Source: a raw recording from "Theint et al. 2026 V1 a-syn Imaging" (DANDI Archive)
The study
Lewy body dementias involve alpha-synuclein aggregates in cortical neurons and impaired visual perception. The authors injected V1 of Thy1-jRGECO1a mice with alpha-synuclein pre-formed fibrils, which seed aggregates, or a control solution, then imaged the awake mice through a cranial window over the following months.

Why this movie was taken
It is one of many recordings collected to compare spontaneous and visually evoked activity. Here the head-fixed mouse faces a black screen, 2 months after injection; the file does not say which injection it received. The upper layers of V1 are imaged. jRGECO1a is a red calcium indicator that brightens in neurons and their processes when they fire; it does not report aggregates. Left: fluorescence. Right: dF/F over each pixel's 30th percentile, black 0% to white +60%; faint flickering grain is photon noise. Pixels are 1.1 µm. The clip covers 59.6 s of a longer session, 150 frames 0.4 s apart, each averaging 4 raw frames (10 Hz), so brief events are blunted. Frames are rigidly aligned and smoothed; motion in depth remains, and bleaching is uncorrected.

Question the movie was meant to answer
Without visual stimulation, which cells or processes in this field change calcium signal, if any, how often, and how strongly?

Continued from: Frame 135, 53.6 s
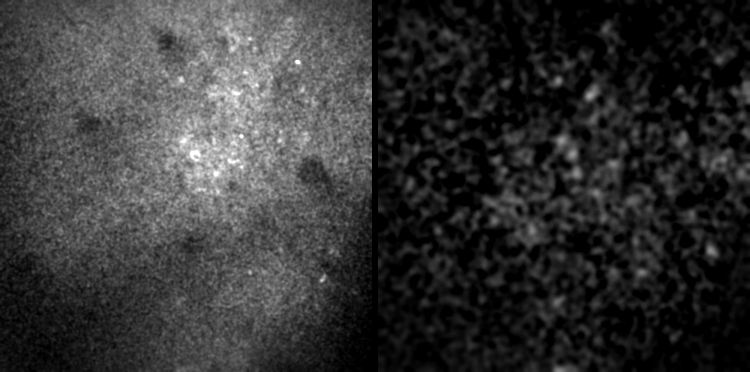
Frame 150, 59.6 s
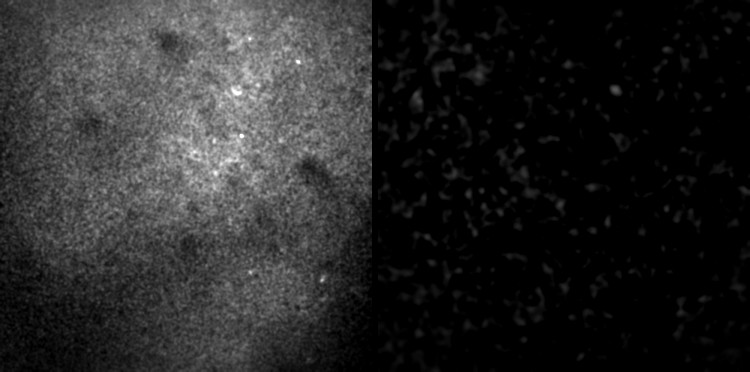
The V1 network ends the clip nearly silent, after two more brief bouts in which a few neurons fire. At 54.4 s the neuropil is at its lowest of the minute. It rises to about 10% in the upper field by 56.0 s and less in the lower field, then falls back by 57.2 s. Within that rise an upper structure that fired at 52.0 s jumps by nearly 50% at 55.6 s, a recurrent lower spot brightens, and the structure above the side vessel that fired for over a second from 38.0 s rises by over 40% at 56.0 s and fades at 56.4 s.

An upper central structure brightens at 56.8 s and loses most of its dF/F by 57.6 s, its resting profile still visible in place.

At 58.4 s two structures flank that position, rising by about 55% and 40%. One is the cell that fired at 33.6 s, on or next to the site active at 53.2 s. Both are weaker in place at 58.8 s and gone by 59.6 s, the tail expected of calcium clearance. The haze rises only slightly with them.

Overall, this minute shows sparse, brief firing of individual neurons, many of them once and some repeatedly, more often when the neuropil is also raised. The tissue stays in register, so most of these signals are calcium; spike counts and true synchrony remain beyond this recording.

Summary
V1 pyramidal neurons excite one another through dense local connections, so spiking continues in near darkness. Spikes admit calcium, jRGECO1a brightens, and clearance dims it within a few hundred milliseconds; in V1 of Thy1-jRGECO1a lines the half-decay is 110-180 ms (PMC6181368). Over this minute the network is mostly quiet (0.0, 32.0, 54.4, 59.6 s), with brief events in structures about 7-11 µm wide, many lying on ring-shaped cell bodies. Clear examples are a side-edge structure that doubles in brightness (16.8 s), a central soma firing in several bouts (17.6-20.0, 49.2-50.0, 52.4 s), a ring-shaped central soma active for about 2 s (40.0-42.0 s), a soma above the side vessel (38.0-39.6 s) and one below the upper dark gap (45.6-48.4 s, then 52.4 s). Signals lasting seconds must be repeated spiking, not slow decay.

Broad neuropil rises of about 10-15% recur, for example at 0.8, 8.8, 16.4, 30.4, 43.6 and 52.8 s, often stronger in one part of the field. The tissue stays in register through them, so movement in depth is not their main cause. The vessels brighten in proportion, so much of the light comes from processes outside the focal plane. Similar rises, vessels included, recur every 4 s in this mouse while it views gratings shown on that schedule, which supports shared neuropil activity. No lasting change in network state is evident.

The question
The movie answers this for the field in view. Without visual stimulation, about 37 sites change calcium clearly, giving about 53 events in the minute by a strict criterion: 24 sites once, 10 twice and 3 three times, with weaker repeats below it. Most events last one or two 0.4 s frames, some 1-3 s. Typical peaks are 40-65% above the local surroundings, and the largest is about 100% (16.8 s), beyond the display's +60% limit. Compact events are about eight times more frequent when the haze is bright than when it is dim. Spike counts, exact synchrony and cell identity remain unresolved, small depth shifts cannot be fully excluded, and with unknown injection nothing can be attributed to alpha-synuclein.

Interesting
1. Broad rises and single-cell firing tend to coincide, yet some cells fire in near silence (49.6 s) or before the haze rises (8.4, 52.4 s). In other work, V1 neuropil is coherent over at least 200 µm and far more so than cell pairs (PMC5519560). The coincidence is fairly secure, the cause is not: running changes pyramidal baseline little in darkness (PMC5946730). Recording running and pupil size, with a calcium-insensitive fluorophore, would test it.

2. Two neighbouring structures beside the steady lower punctum fire at different times, one at 8.4, 28.4 and 31.2 s, the other, ring-shaped, at 38.0 and 44.4-45.2 s. They are roughly 10-14 µm apart, so at low resolution they look like one recurrent cell. A few neurons may still carry much of the ongoing activity. Confidence is moderate; the full session and a Z-stack would test identity and repetition.

3. A few puncta stay bright from 0.0 to 59.6 s with little dF/F. jRGECO1a accumulates in lysosomes as bright, weakly responding puncta (PMC4846379, PMC6181368); lipofuscin is another possibility. Their persistence is clear, their identity a guess. Spectral imaging, then LAMP1 and phospho-synuclein staining of the same field, would distinguish these from aggregates.

